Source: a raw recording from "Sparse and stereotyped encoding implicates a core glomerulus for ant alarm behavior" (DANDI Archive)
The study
The authors image odour-evoked calcium signals in the antennal lobe, the brain's first smell centre, of living ants, and ask how alarm pheromones are represented across its glomeruli and how alike this is between individuals.

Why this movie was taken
It is one of many recordings, in several ants, of alarm pheromones, general odorants or paraffin oil (negative control). It belongs to the general odorant set: 48% ethylpyrazine, given from 2.3 to 7.3 s to a 55-day-old worker (ant1-m10-d6-y2022; ie1-DsRed, ObirOrco-QF2, 15xQUAS-GCaMP6s). GCaMP6s in olfactory sensory neuron axons brightens as calcium rises. Right lobe; in the original, up is lateral and right anterior, but the picture may be rotated or mirrored. Left panel: fluorescence, dim planes brightened. Right panel: rise over the first two volumes, black 0% or less to white +245%; falls are not shown. Both are maximum projections of 8 of 33 planes (35-140 µm deep, 15 µm apart), so depth is lost. 40 volumes, 0-47.18 s, 0.83 per second; 0.385 µm per pixel. Sideways movement was cancelled, bleaching was not; movement or depth drift can cause speckle, patches or bright edges at right. Nobody chose this recording for what it shows.

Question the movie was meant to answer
Does calcium in the sensory axons change around the ethylpyrazine stimulus, and if so where and when?

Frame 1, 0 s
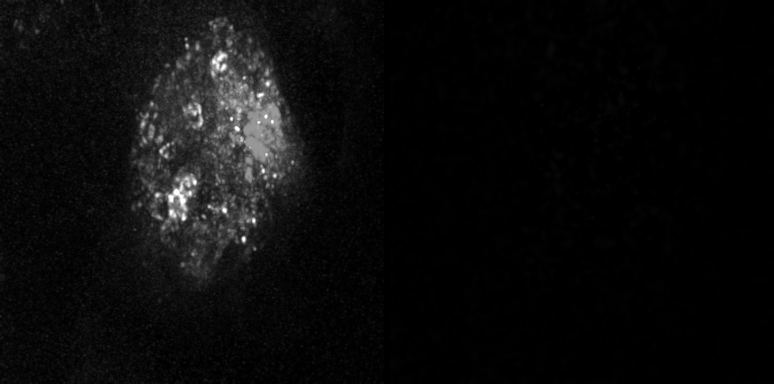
The antennal lobe is at rest, with the odour still about two seconds away. Olfactory sensory neurons in the antenna send axons here. In insects generally, neurons sharing an odorant receptor converge on the same glomerulus, where they synapse onto projection neurons and local interneurons. Clonal raider ants have roughly 500 glomeruli, so an odour can be encoded by which of them become active. When a receptor-Orco channel opens, the neuron depolarises and spikes, and calcium enters its axon terminals, driving transmitter release. GCaMP6s is expressed only in Orco-positive axons, so it reports the input to the lobe, not the output of projection neurons.

Resting fluorescence already outlines an oval lobe, with granular, ring-like clusters that are probably axon terminals lining individual glomeruli. Their differing brightness could reflect axon density, reporter level or resting calcium, and does not show that the brighter ones are active. One flat, uniform patch along the lobe's edge looks clipped, so rises there could be hidden.

The change map is nearly black, as expected, because this volume is part of its own baseline. The test is whether ethylpyrazine raises calcium in a few glomeruli, in many, or in none.

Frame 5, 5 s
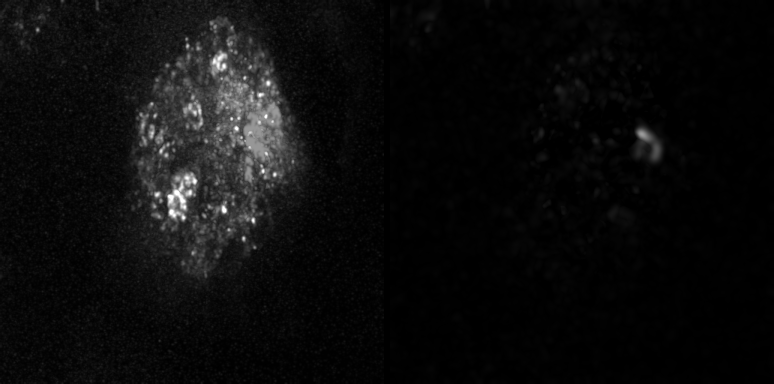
Ethylpyrazine now appears to be driving calcium into a small set of sensory axons, probably serving one glomerulus or a few neighbours rather than the whole lobe. The rise is a compact hook at the lobe's edge, reaching roughly half the map's range or more. Its bright rim and dimmer centre would fit axon terminals lining a glomerulus, though adjacent glomeruli at different depths could overlap to give the same shape.

The site has at most a faint glow at 4 s, barely above the flicker, then rises steeply by 5 s, over two seconds after odour onset. That lag probably combines odour travel to the antenna, receptor activation, spike conduction and the slow rise of GCaMP6s.

The hook maps onto the flat, clipped-looking patch, so that patch did not hide this rise. A smooth, much weaker patch nearby may be a second input. Scattered speckle accompanies a slight change in the lobe's texture, so I read it as movement; the hook's confinement makes movement a poorer explanation there.

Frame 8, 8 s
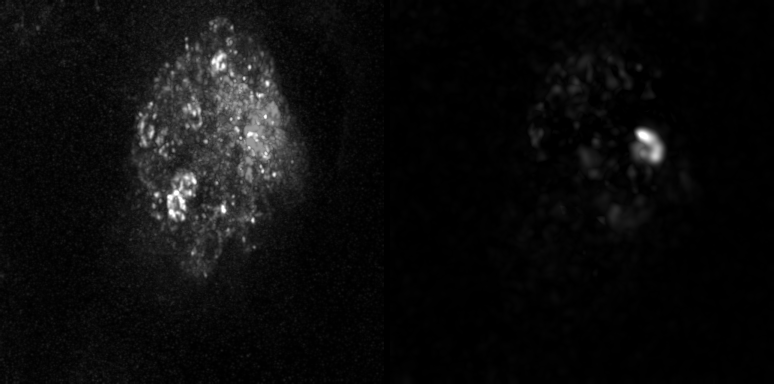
Calcium keeps building in the same sensory axons for as long as ethylpyrazine is present, and is still high just after the odour ends at 7.3 s. The hook brightens volume by volume without moving, its upper arm nears the top of the map at 7 s and reaches it at 8 s, and the dimmer centre fills in. Resting fluorescence shows it too: granules light up inside the flat patch along the upper arm from 5-6 s, probably calcium-loaded axon terminals. Sustained firing probably drives this, with GCaMP6s summing calcium over seconds; slow odour clearance and indicator decay could explain the persistence. The upper arm stays stronger than the lower one, which could mean two neighbouring glomeruli with different sensitivity, or uneven axon density in one.

The weak patch noted earlier has strengthened, and another has emerged mid-lobe since 7 s. Either could be a weaker input, but both grow alongside speckle spreading over much of the lobe. Resting texture away from the hook shifts too, so slow depth drift may contribute. The strong response remains confined to one site.

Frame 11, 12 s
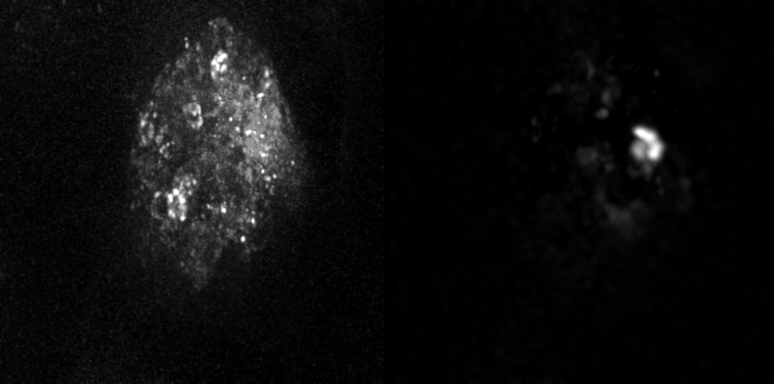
The sensory axons that answered ethylpyrazine are still loading calcium almost five seconds after the odour ended. The lower arm of the hook climbs steadily from 8 to 12 s and now nearly matches the upper arm, which is too close to the map's ceiling to show whether it has levelled off. Slow GCaMP6s decay could hold a signal up but should not make it keep rising, so these axons are probably still being driven, perhaps by concentrated odour lingering in the airflow or around the antennal receptors. Depth drift may add to the rise, since resting texture still shifts.

The dimmer centre has become a rounded patch separated from the outer arm by a dark groove. That makes two or more neighbouring glomeruli somewhat more plausible, though axons lining one glomerulus unevenly remain possible.

The weak patches elsewhere persist without clear growth, while speckle in the upper lobe thins. Neither keeps pace with the hook, so the sustained rise looks local.

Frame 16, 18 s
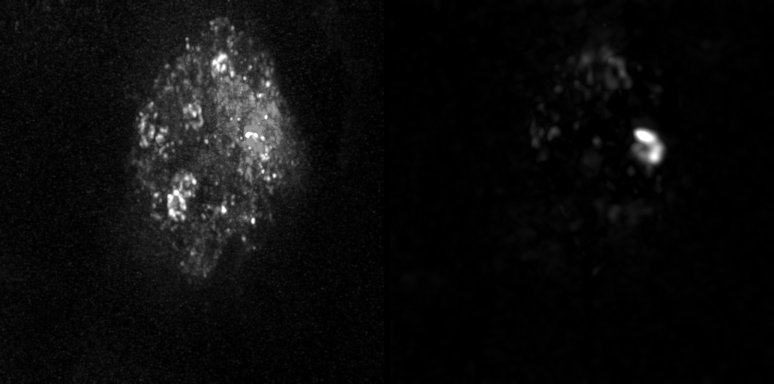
The responding axons still hold high calcium almost 11 seconds after ethylpyrazine ended, with no firm sign yet that they are clearing it. The upper arm stays at the map's ceiling, where a slow fall or rise would be hidden, and the lower arm dips at 16 s but is back near the ceiling by 17-18 s. Only the inner patch weakens: it loses about a third of its 12-13 s rise, mostly between 15 and 16 s, and is a dim, broken ring by 18 s. Its axons could be recovering sooner, as a neighbouring glomerulus with a less sensitive receptor might.

Depth drift explains the fading at least as well. The lobe's resting texture at 18 s resembles 8 s more than 12 s, and the inner patch is about as bright as it was at 8 s. The bright granules along the upper arm first lit up as the response began, so they are probably calcium-loaded terminals, though focus may add to them. The speckle and arc that strengthen in the upper lobe at 17-18 s, beside a bright resting cluster, look like movement rather than late recruitment. The weak mid-lobe and lower patches fade, compatible with weak inputs ending or with drift.

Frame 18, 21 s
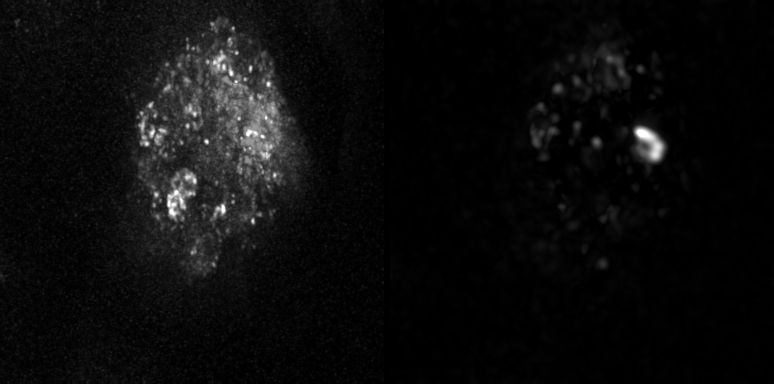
Calcium probably stays high in the responding axons more than 13 seconds after ethylpyrazine ended, although recovery may now be reaching the most strongly driven ones. The upper arm's core at the map's ceiling shrinks by 21 s, its first hint of decline, and the lower arm's peak softens. Lingering odour or slow calcium clearance could sustain the rest.

The inner patch dims a little more at 19 s, then forms the dim side of a nearly closed ring around a darker centre. Axons lining one glomerulus fit this shape as well as neighbouring glomeruli do.

Depth drift is now harder to dismiss. Resting clusters in the upper and middle lobe lose definition, while new granules sharpen elsewhere. Speckle grows along the far side of the lobe, tracing a resting cluster, and a mid-lobe spot brightens near a newly sharp granule. I read these as axons shifting in depth, not late odour responses.

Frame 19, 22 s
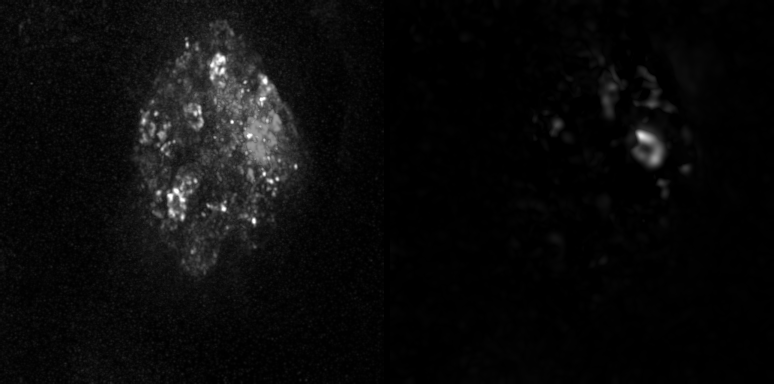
The responding axons still hold raised calcium about 15 seconds after ethylpyrazine ended, but the sudden drop in this volume probably owes more to the lobe moving than to calcium clearance. Within about a second the whole upper arm falls below the map's ceiling, staying brightest at its tip, and the lower arm loses about a third of its rise. In the same step resting axon clusters in the upper and middle lobe regain their ring-like definition, but clusters along the lobe's edge sharpen that were not distinct before. Real recovery, with transmitter release winding down, may contribute but cannot be separated here.

The far-side speckle and mid-lobe spot largely vanish as new patches appear near the lobe's edge, which supports reading them as axons shifting in depth. The lobe has not simply returned to its starting depth: its texture as a whole fits the start no better than at 21 s, so it has probably swung past it the other way. This volume may therefore understate the response. The ring keeps its place and shape, so input remains confined to one site.

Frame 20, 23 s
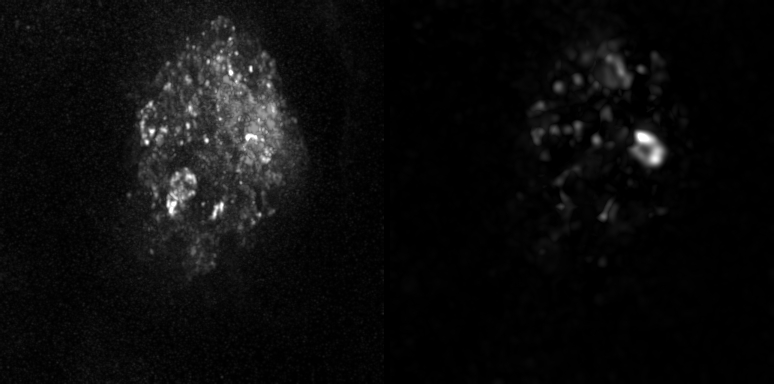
The same sensory axons still carry raised calcium about 16 seconds after ethylpyrazine ended, but their apparent rebound is probably the lobe shifting in depth again rather than a new burst of firing. In one volume the ring's upper arm returns to the map's ceiling and the lower arm brightens sharply, with no second odour pulse to drive it. In the same step the resting axon clusters of the upper and middle lobe lose their ring-like definition, and granules sharpen where the upper arm lies, much as they did at 18-21 s.

Faint spots now appear across much of the lobe, some matching newly visible granules, so I read them as axons moving into focus rather than other glomeruli being recruited.

This reversal strengthens the view that the 22 s drop was mostly movement. The ring stays high and keeps its place in both states, so lasting local calcium remains likely, but its time course cannot be read from these swings.

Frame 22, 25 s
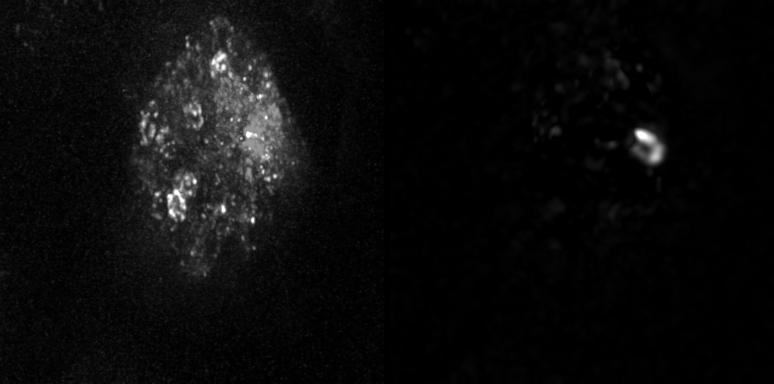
Calcium very probably remains high in this one set of sensory axons about 18 seconds after ethylpyrazine ended. As the lobe settles back toward its starting depth, resting axon clusters begin to reappear at 24 s and regain their ring-like definition by 25 s, along with the flat patch at the lobe's edge. The spots scattered over the lobe fade in parallel and are nearly gone by 25 s, as expected if they were axons shifted in depth rather than recruited glomeruli.

The responding ring survives that return. Its upper arm narrows but keeps a core at the map's ceiling, while its lower arm dims moderately. Drift alone would not easily leave such a strong, isolated rise, so local calcium is the better explanation. The resting texture now fits 18 s well, yet the lower arm is about a quarter weaker than then, so some true recovery may have begun, with bleaching and imperfect depth match as alternatives. Lingering odour or prolonged firing after this concentrated stimulus could sustain the calcium; the movie cannot tell which.

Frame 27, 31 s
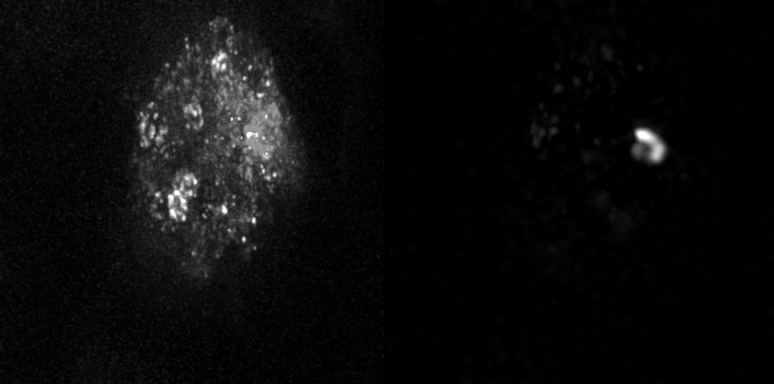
The responding axons still hold high calcium about 24 seconds after ethylpyrazine ended, and this is the best evidence so far that the persistence is real. Resting axon clusters keep their ring-like definition from 27 to 31 s, so the lobe has largely stopped shifting in depth, yet the upper arm keeps a core at the map's ceiling and the lower arm stays strong, with only small fluctuations. The lower arm is nevertheless about a fifth below its 12-13 s peak, so some calcium may be clearing, though bleaching would lower the signal too. GCaMP6s usually decays within seconds, so these axons are probably still being driven, by lingering odour or prolonged receptor firing.

The inner axons again form a rounded patch set off by a dark groove, much as at 12 s, and dim by about a third between 27 and 31 s. The patch's return at 27 s suggests that drift caused much of its earlier fading. The recurring shape modestly favours neighbouring glomeruli over one unevenly lined glomerulus.

A faint, smooth patch lower in the lobe also reappears, possibly a weak input, but it is close to the flicker.

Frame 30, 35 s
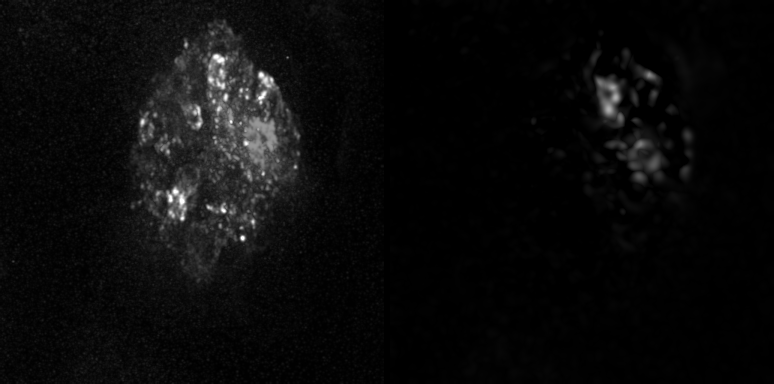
These sensory axons probably still carry raised calcium at 34 s, almost 27 seconds after ethylpyrazine ended. Their collapse in the next volume is best explained by the lobe moving abruptly in depth. Up to 34 s the resting clusters are steady and the upper arm keeps its core at the map's ceiling. By 35 s the response has dropped to a weak, broken ring, a fall probably too steep for calcium clearance and GCaMP6s decay alone.

The resting axons change in the same step: clusters in the lower and far-side lobe thin or lose their outlines, and others appear or sharpen in the upper lobe and along its edge. The strongest new rises match these newly sharp clusters, so late recruitment of other glomeruli is unlikely. Contraction of head or gut muscle could jolt the brain like this, but that is a guess. The residual ring may be the same axons, now partly out of focus. Whether recovery has begun cannot be read here.

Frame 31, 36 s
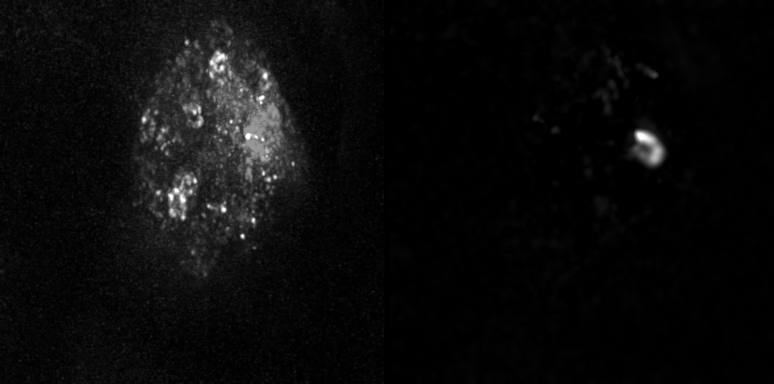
The same sensory axons still hold raised calcium almost 29 seconds after ethylpyrazine ended, so their collapse at 35 s was mostly a jolt of the lobe and not recovery. Within one volume the upper arm regains a core at the map's ceiling and the lower arm is strong again, only slightly below 34 s. Over the same step the resting clusters in the lower and far-side lobe recover much of their ring-like outline. The apparent rises in the upper lobe and along its edge nearly vanish, so those axons had shifted in depth, with no other glomeruli lastingly recruited.

The lobe is only part of the way back, since a cluster along its edge stays sharper than at the start. A second burst of firing confined to these axons would still not explain why texture across the lobe changed with them. Continued receptor drive, perhaps from lingering odour, remains the likelier cause of the persistence.

The inner axons now form the dim side of a nearly closed ring, without the clear groove seen at 31 s. Their shape changes with depth, so it cannot settle whether one glomerulus or several respond.

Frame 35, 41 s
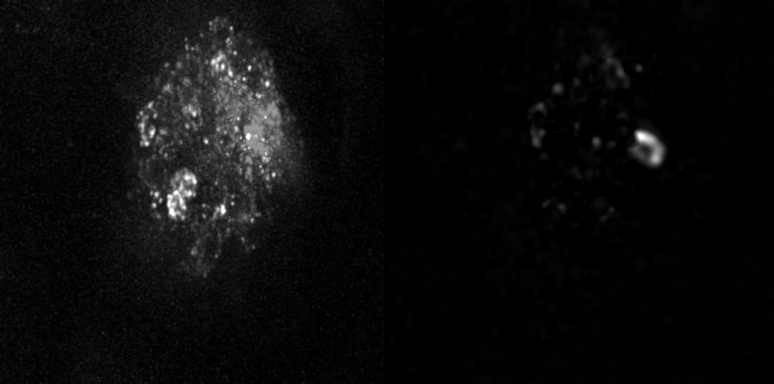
The same sensory axons still carry raised calcium almost 34 seconds after ethylpyrazine ended, but they are probably beginning to recover slowly. At 38 s the resting texture closely fits 18 s, yet the lower arm's rise is more than a quarter smaller. Similar declines appear at 41 s against 21 s. Gradual dimming of the whole lobe, probably bleaching, may account for part of this.

The sharper dip at 39 s takes the upper arm below the map's ceiling and weakens the lower arm, but both rebound by 40 s. GCaMP6s decays too slowly for such a dip to be read simply as firing stopping and restarting, so a small depth shift is likelier. At 39 s resting clusters are ring-like and speckle is sparse, but the texture resembles 22 and 36 s more than the start, so this volume probably understates the response as 22 s did.

By 41 s the lobe has drifted again: mid-lobe and upper clusters lose definition and granules sharpen. The new rises trace a far-side resting cluster and scattered granules, much as at 18-21 s, so these axons have probably moved in depth; late recruitment of their glomeruli is less likely. The input remains confined to one site.

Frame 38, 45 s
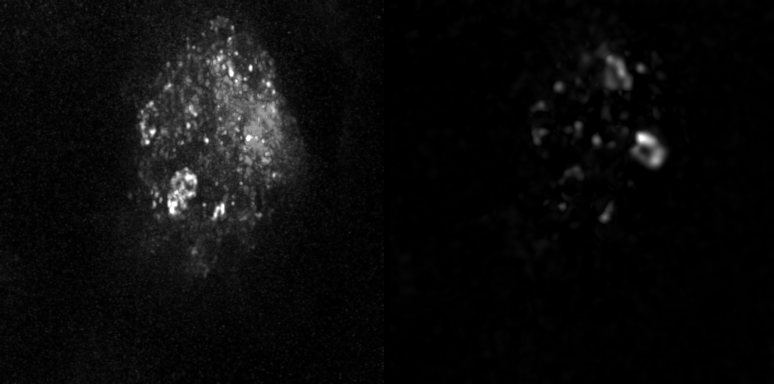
The same sensory axons still hold raised calcium more than 37 seconds after ethylpyrazine ended, though less than before. At 44 s the mid-lobe resting cluster regains its ring-like outline and much of the speckle fades, yet the upper arm keeps a small core at the map's ceiling and the lower arm stays well above rest. By 45 s the cluster blurs and scattered spots return, so axons have probably shifted in depth again, but the ring changes little between these two states. The texture at 45 s is most like that at 23 s among earlier drifted volumes, and the lower arm's rise is about a third smaller than it was then. With depth roughly matched, slow recovery is a likely contributor, alongside gradual bleaching.

One upper-lobe patch behaves differently: it strengthens from 41 to 44 s and persists while most other spots fade. A weak, late calcium rise in another glomerulus is possible. But it lies beside a bright resting cluster, where speckle appeared during earlier drift, so uneven tissue movement remains likelier.

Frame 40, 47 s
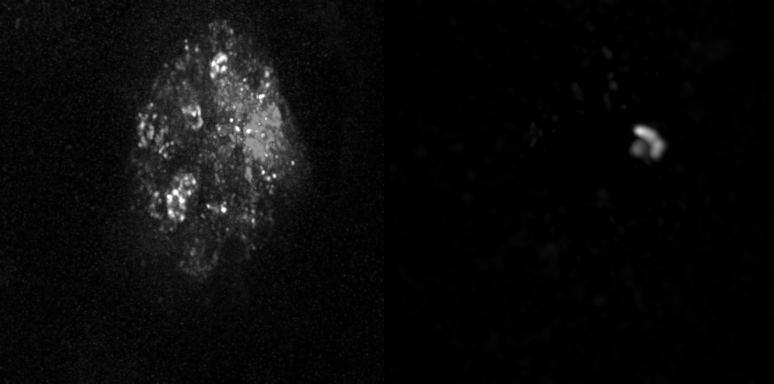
Calcium is still raised in the same sensory axons almost 40 seconds after ethylpyrazine ended, and this last volume is among the cleanest evidence both that it persists and that it is slowly falling. The lobe has jumped back close to its starting depth: between 46 and 47 s the upper and mid-lobe resting clusters regain their ring-like outlines, the flat edge patch returns and nearly all speckle disappears. The upper-lobe patch I considered a possible late response vanishes in the same step, so it was almost certainly axons shifted in depth.

The hook and its dimmer inner patch, split by a groove, return as at 12 and 31 s. This shape recurs when the depth match is good, modestly favouring neighbouring glomeruli over one. The texture fits 11-13 s well, yet the upper arm is now wholly below the map's ceiling and the lower arm's rise is about two fifths smaller than at 12 s. The lobe's overall dimming since then, probably bleaching, could explain roughly half of that loss, so slow recovery is likely, with residual depth mismatch as a caveat.

Ethylpyrazine was thus followed by one confined, long-lasting input, probably sustained by lingering odour or prolonged receptor firing; weaker inputs elsewhere remain unproven.

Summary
Olfactory sensory neurons carry odour signals from the antenna to glomeruli of the antennal lobe, where calcium entering their axon terminals drives transmitter release. GCaMP6s in Orco-positive axons reports this input only.

At 0 s the lobe is at rest, with ring-like clusters of axons visible. Ethylpyrazine arrives at 2.3 s. Between 4 and 5 s calcium rises steeply in one compact site at the lobe's edge, probably one glomerulus or a few neighbours. It builds through the odour pulse and, in the lower arm, until about 12 s, almost five seconds after odour offset. The same axons still hold raised calcium at 47 s, but the lower arm's rise is then about two fifths below its 12 s peak at a similar depth. Bleaching could explain roughly half of that, so slow recovery is likely.

The lobe also shifts repeatedly in depth. At 18–24, 41–42 and 45 s upper and mid-lobe resting clusters blur while speckle appears elsewhere; at 22, 35 and, more weakly, 39 s it appears displaced another way and the response drops briefly. These jumps are movement, not firing that stops and restarts.

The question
Partly answered. Yes, calcium rises in sensory axons after ethylpyrazine, at one confined site at the lobe's edge. The steep rise begins between 4 and 5 s and the signal lasts to the end. The 5, 8 and 12 s volumes show onset and growth; 29, 31 and 47 s, when resting clusters match the start well, show persistence best.

Peak size and recovery rate are unclear, because the upper arm reaches the map's ceiling and depth drift alters it. Weaker inputs elsewhere are unproven, falls are not displayed, and glomeruli between the shown planes could be missed. A second ethylpyrazine recording from this ant shows the same site responding to its end, whereas ethanol gives only a weak rise there and stronger ones elsewhere, so the response depends on the odour. No paraffin oil trial was compared.

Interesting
1. Input outlasts the odour by almost 40 s. Lingering odour or prolonged receptor firing could sustain it. The ethanol signals in this ant are largely gone by the end of that recording, so a sluggish indicator is an unlikely cause. I am fairly confident that it persists, but not why. Measuring odour at the antenna with a photoionisation detector, while recording from the sensilla, would separate these causes.

2. Strong input stays sparse here despite a 48% stimulus, in a lobe of about 500 glomeruli (PMC11265976). The receptors involved may be narrowly tuned, or few may bind this pyrazine. Another ant given the same stimulus shows additional, weaker patches, so sparseness may vary between individuals. A concentration series with repeated trials, paraffin oil controls and all 33 planes would test it.

3. The response has parts of unequal strength. A dimmer inner patch, split off by a groove, recurs at 12, 31 and 47 s when the depth match is good. It could be a neighbouring, less sensitive glomerulus, or uneven axons within one; I only modestly favour neighbours. Finer depth sampling with motion correction, then staining glomerular boundaries in the same lobe, could decide.

